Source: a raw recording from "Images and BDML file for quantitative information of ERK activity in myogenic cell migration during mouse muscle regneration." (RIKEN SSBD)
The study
Hindlimb muscle of live mice was injured with cardiotoxin and imaged by two-photon microscopy. At 3 days after injury, mice were imaged before and after DMSO, a MEK inhibitor or a CDK inhibitor, to study myogenic cell migration.

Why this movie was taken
It is one of many recordings in that collection, from the session after intravenous roscovitine (CDK1/2 inhibitor, 0.05 mg/kg, per the file name) in an R26R-EKAREV/Pax7-CreERT2 mouse. Time since injection is unknown; the injection is not in the movie. Green: nuclei of Pax7-lineage myogenic cells carrying EKAREV-NLS; CFP and FRET are summed, so brightness does not report ERK activity. Magenta: tdKeima in non-recombined cells, mainly myofibres. Both may include autofluorescence or bleed-through. Single panel, 7 frames about 5 min apart (0 to 30 min), 0.795 µm per pixel, an excerpt of a longer session. Each frame projects an 80 µm stack (green maximum, magenta mean). Two files join at frame 4, where focus and brightness can step. Sideways drift was corrected; depth drift and deformation remain, so nuclei can fade, appear or shift together.

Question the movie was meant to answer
How, if at all, do myogenic nuclei change position and shape over 30 min after CDK1/2 inhibitor injection?

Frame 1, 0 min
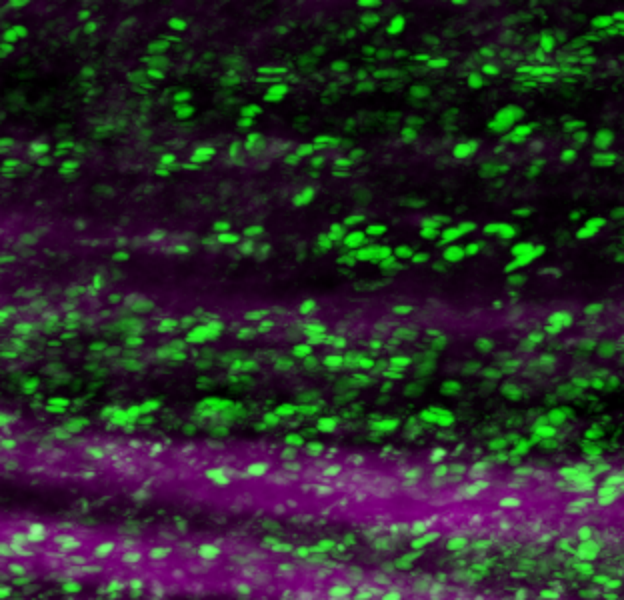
This is regenerating hindlimb muscle three days after cardiotoxin, when the Pax7 lineage is rebuilding destroyed fibres. In regenerating muscle generally, satellite cells leave quiescence, divide, and migrate along the basal lamina sleeves left by dead fibres before differentiating and fusing; immune cells clear debris around them. ERK signalling supports this proliferation and motility, and CDK1/2 drive S phase and mitotic entry. Roscovitine therefore tests whether migration depends on cell-cycle activity, although it also hits other kinases such as CDK5, CDK7 and CDK9. EKAREV-NLS marks only nuclei, so cell bodies and protrusions are invisible, and summed brightness says nothing about ERK activity.

The lineage has already expanded: labelled nuclei are far denser than the sparse satellite cells of resting muscle. Most are oval and lie in rows along the fibre axis, which suggests that surviving sleeves or fibres confine and guide the cells. Tight groups, as in the close-up, could be recent daughters, gathering myoblasts or nuclei overlapping in depth. tdKeima is strongest in two bands along one side, probably surviving fibres, and weak elsewhere, consistent with extensive fibre loss, though depth and uneven signal could contribute. With the drug already given, one frame cannot show whether these cells are moving or arrested.

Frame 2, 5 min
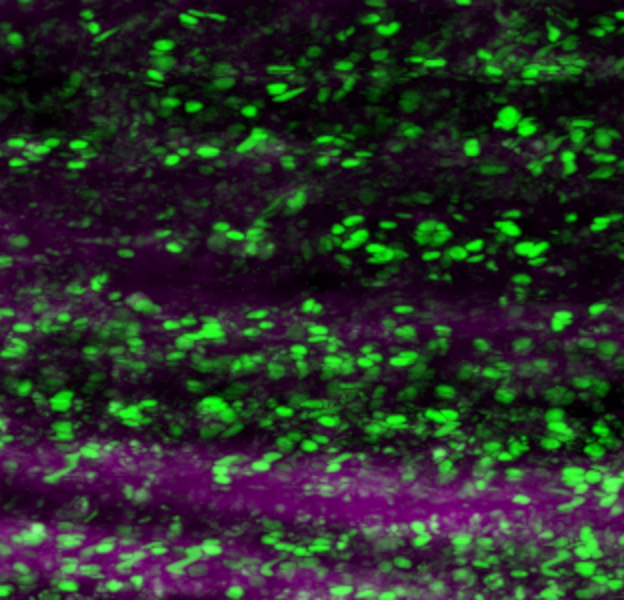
The myogenic population keeps its arrangement along the fibre axis, while individual nuclei change outline and local grouping within five minutes. Rows remain in place beside the tdKeima-positive fibres, and many small shifts run the same way, which suggests tissue movement rather than each cell crawling. The largest is an isolated nucleus on the upper surviving fibre, which lies about 9 µm further along while nuclei around it shift 0 to 5 µm. That is fast for a myoblast, so crawling and local deformation may both contribute.

Shape changes are clearer. In the dense group beside the nucleus-poor strip, elongated nuclei give way to a mottled rosette about 30 by 20 µm. That is too broad for one rounded mitotic nucleus when typical nuclei here are about 13 by 7 µm, so several nuclei probably overlap in depth or were distorted together. On the surviving fibres, several nuclei trail slender streaks that tilt the same way; muscle motion during the stack explains these better than cells squeezing through sleeves. None of this yet shows a drug effect.

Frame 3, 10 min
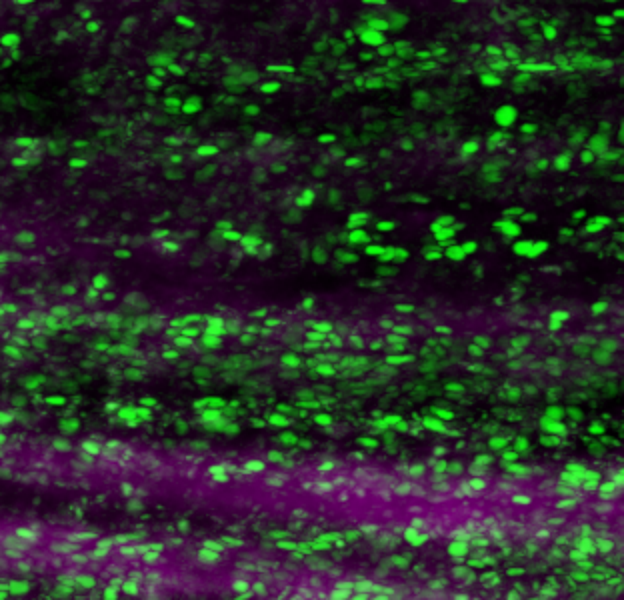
The myogenic cells mostly hold their places along the fibre axis, with no collective migration in this interval. In the upper tissue, however, one bright nucleus shifts about 6 µm along the axis while the nuclei beside it move less than 2 µm, so it is probably crawling by itself. In cardiotoxin-injured mouse muscle, myogenic cells average 28.5 µm per hour along the fibre axis, or about 2.4 µm in five minutes (PMC12917047), so most steps between frames should be this hard to see. Beside the dark, nucleus-poor strip, a touching pair has barely moved in ten minutes, which fits cells seated in sleeves or against fibres.

The mottled profile has resolved into a stack of elongated nuclei, as expected if it was a cluster rather than one cell. Elsewhere, whole groups change together: densely packed nuclei appear in the upper tissue and central band, while the slender streaks on the surviving fibres vanish. Depth drift probably brought different layers into view. Without pre-drug frames of this animal, the stability of most cells could reflect CDK inhibition or ordinary slow movement.

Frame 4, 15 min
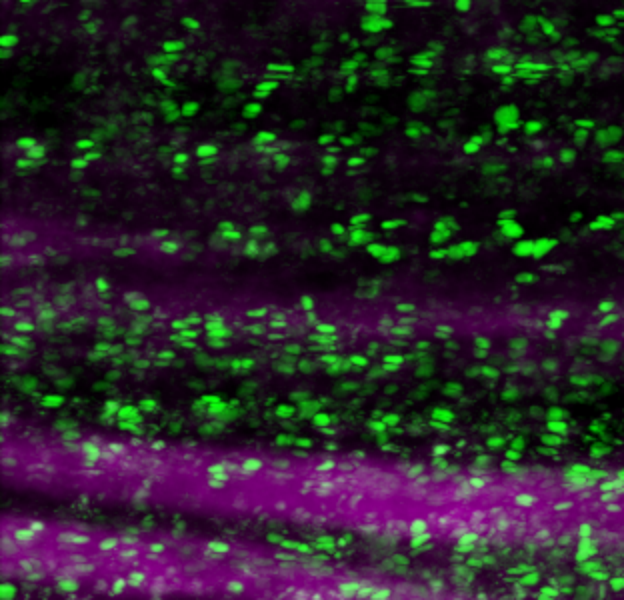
The myogenic rows show no coordinated advance, but individual cells now separate from their neighbours along the fibre axis. In the upper tissue, one nucleus has travelled about 9 µm since the start and another, in a nearby row, about 10 µm the opposite way, while nuclei between and beside them have shifted only 2 to 3 µm. Opposite movement of close neighbours is hard to explain by whole-tissue drift, so these cells are probably crawling within their own tracks; layers sliding at different depths remain possible. Beside the nucleus-poor strip, the groups keep their order and the touching pair is still together, so other cells stay put.

Several nuclei now look doubled or tripled into parallel ovals, including a pair at the fibre edge that has become a trio. Division is unlikely to produce so many at once; muscle movement between optical slices could repeat one nucleus in the projection. That also makes my reading of stacked profiles as separate nuclei less secure.

The tdKeima-positive fibres look brighter and broader, but five minutes is too short for fibre regrowth; a depth or brightness change, perhaps at the file join, is likelier. No division or drug-specific response is evident.

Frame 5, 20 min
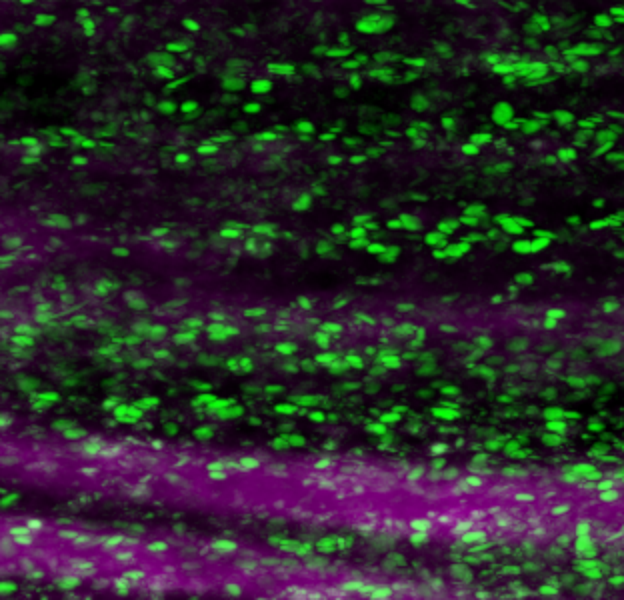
A minority of myogenic cells keep travelling along the fibre axis while the population as a whole stays in place. In the upper tissue, the nucleus moving one way gains another 4 µm, about 13 µm in 20 minutes, and the nuclei beside it barely follow. On the lower surviving fibre, a bright nucleus shifts about 5 µm and the next one along the row about 1 µm, so spacing on the fibre is changing. Most other cells hold their positions. Beside the nucleus-poor strip, the touching pair remains together with the cleft already visible at 15 min; they are probably two adjacent myoblasts. In the central band, the centres of two small, compact nuclei lie about 11 µm apart, up from 9 µm. They could be recent daughters moving apart, but no division was seen. A large, smooth, round nucleus in the upper tissue gives no sign of entering mitosis.

Extra nuclei fill gaps in several groups at once, and slender oblique profiles are visible again elsewhere; depth drift explains this better than simultaneous arrival. Some stacked profiles have merged into single ovals, supporting motion artefact for those.

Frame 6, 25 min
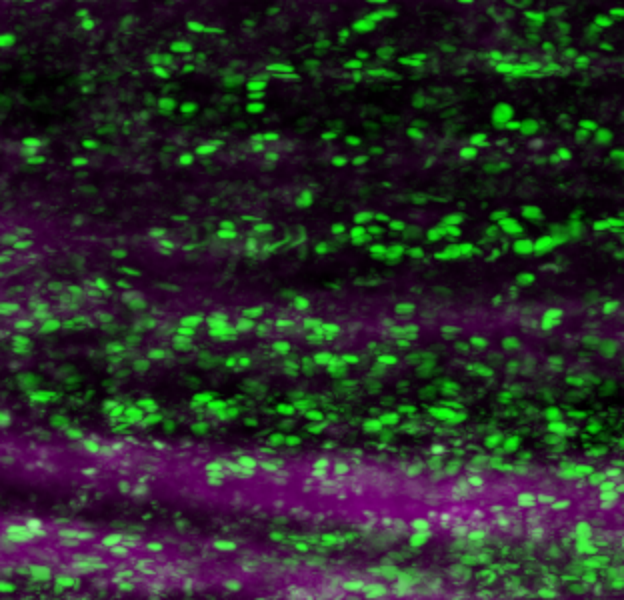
Individual myogenic cells continue along the fibre axis in both directions, and neither direction dominates. In the upper tissue, one nucleus gains another 4 µm, about 17 µm since the start, while three in nearby rows each advance 3 to 4 µm the opposite way. Such steady small steps amid slower neighbours fit crawling inside separate sleeves better than drift of the whole muscle. Other cells do not travel: beside the nucleus-poor strip, the touching pair is still in contact after 25 minutes and its cleft persists, which strengthens the reading of two stable neighbours. The large round nucleus stays in place with a smooth outline, so it gives no sign of mitotic entry.

The outlines that do change probably reflect muscle movement more than cell behaviour. A broad mottled nucleus near the top becomes a narrow oblique chain, two stacked nuclei by the weak tdKeima band merge into one bent profile, and many ovals across the central tissue split into parallel copies together. A few hazy, curved streaks could be smeared nuclei or deforming cells, but they appear amid this distortion. A CDK effect is still unproven.

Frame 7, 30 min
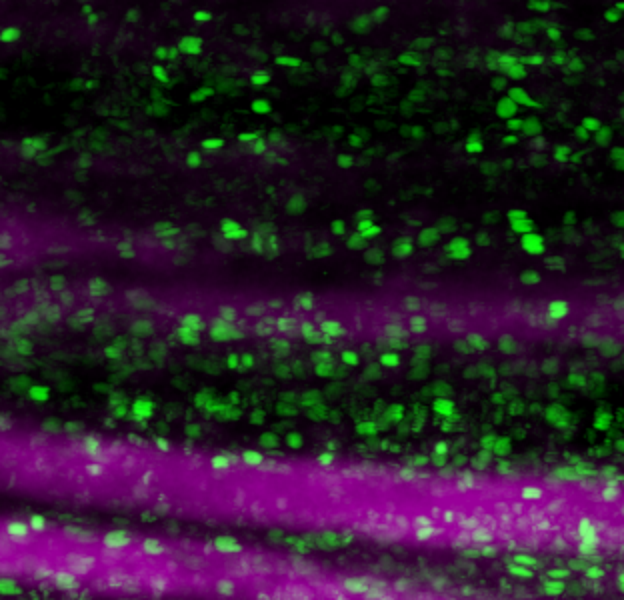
The myogenic population ends the half hour in the same bands along the fibre axis, with no collective migration, although the individual travellers in the upper tissue remain displaced from their neighbours. Most upper nuclei, including ones that had stayed put, shift about 3 to 8 µm the same way in this last step, so much of it belongs to the tissue rather than to crawling. The large round nucleus is still smooth and non-mitotic. The compact pair in the central band persists, its centres now about 13 µm apart against 11 µm before.

Nuclear shape changes almost everywhere at once. Slender ovals give way to shorter, rounder profiles, many notched or striped, while the tdKeima-positive fibres look brighter and broader. Simultaneous mitotic rounding is implausible, especially under CDK inhibition, and fibres do not regrow in five minutes; muscle shift or deformation between optical slices explains both better. Beside the nucleus-poor strip, the touching pair is now one compact profile, so my reading of two stable neighbours is less secure.

A teardrop nucleus with a thin tail appears beside the large round one. It could be deforming as its cell crawls, but one frame cannot show that. No division is demonstrated, and without pre-drug frames of this animal nothing here can be credited to roscovitine.

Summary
Three days after cardiotoxin, the Pax7 lineage is rebuilding muscle. In other studies of regenerating muscle, myoblasts proliferate and migrate along the fibre axis before fusing. Here an expanded population lies in rows along that axis, with two tdKeima-positive bands, probably surviving fibres, along one side. From 0 to 30 min the rows persisted without collective migration, but within them a minority of nuclei moved along the axis in both directions while close neighbours stayed.

The clearest are in the upper tissue: by 25 min one nucleus had moved about 17 µm one way and another about 15 µm the other, while nuclei beside them shifted less than 5 µm. The 30 µm mottled profile at 5 min was too broad for one mitotic nucleus and resolved by 10 min. Widespread splitting at 15 and 25 min, and rounding at 30 min, fit tissue motion better than cell behaviour. No division was demonstrated.

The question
Most myogenic nuclei keep their positions, while some travel independently along the fibre axis. Of 103 nuclei followed for the first 20 min, 34 shifted more than 6 µm along the axis relative to their neighbours, against 11 across it; crowding makes some of these matches uncertain. In an uninjured muscle followed the same way, 1 of 48 did so along the axis and none across. The best individual rates, about 35 to 40 µm per hour, lie near the 28.5 µm per hour average reported for myogenic cells three days after cardiotoxin (PMC12917047), so migration was not abolished. Outlines change often, but whole groups change together, so most shape change cannot be assigned to the cells.

Whether roscovitine slowed migration stays open, since this animal has no pre-drug frames here. In another animal, the same field had 43 of 156 such shifts before the drug and 6 of 82 after, which hints at slowing; without a vehicle comparison, time under anaesthesia or image quality could also explain it.

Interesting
First, neighbouring nuclei in the upper tissue move in opposite directions, steadily over 25 min. They could be myoblasts crawling both ways inside ghost sleeves. Confidence is moderate to good; sliding between depth layers could contribute. The isolated nucleus on the upper surviving fibre is weaker evidence: it ended about 17 µm along, but 9 µm came in the first five minutes and little between 5 and 25 min. Three-dimensional tracking with a membrane reporter would test both.

Second, two small, compact nuclei in the central band go from about 9 to 13 µm apart over 30 min. They could be recent daughters separating; in other work, wild-type sisters move in opposite directions within an hour of mitosis (PMC12917047). Confidence is low, because both are present at 0 min, they blur at 10 min, and tissue deformation could widen the gap. A histone reporter imaged from before the split would settle it.

Third, a compact chain of nuclei persists from 0 to 30 min in the dark gap between the two surviving fibres. It could be myoblasts filling a ghost sleeve or, less likely at three days, a nascent myotube. The chain is clear, but its identity is uncertain. Laminin, myogenin and embryonic myosin staining, with a membrane label, would separate these.

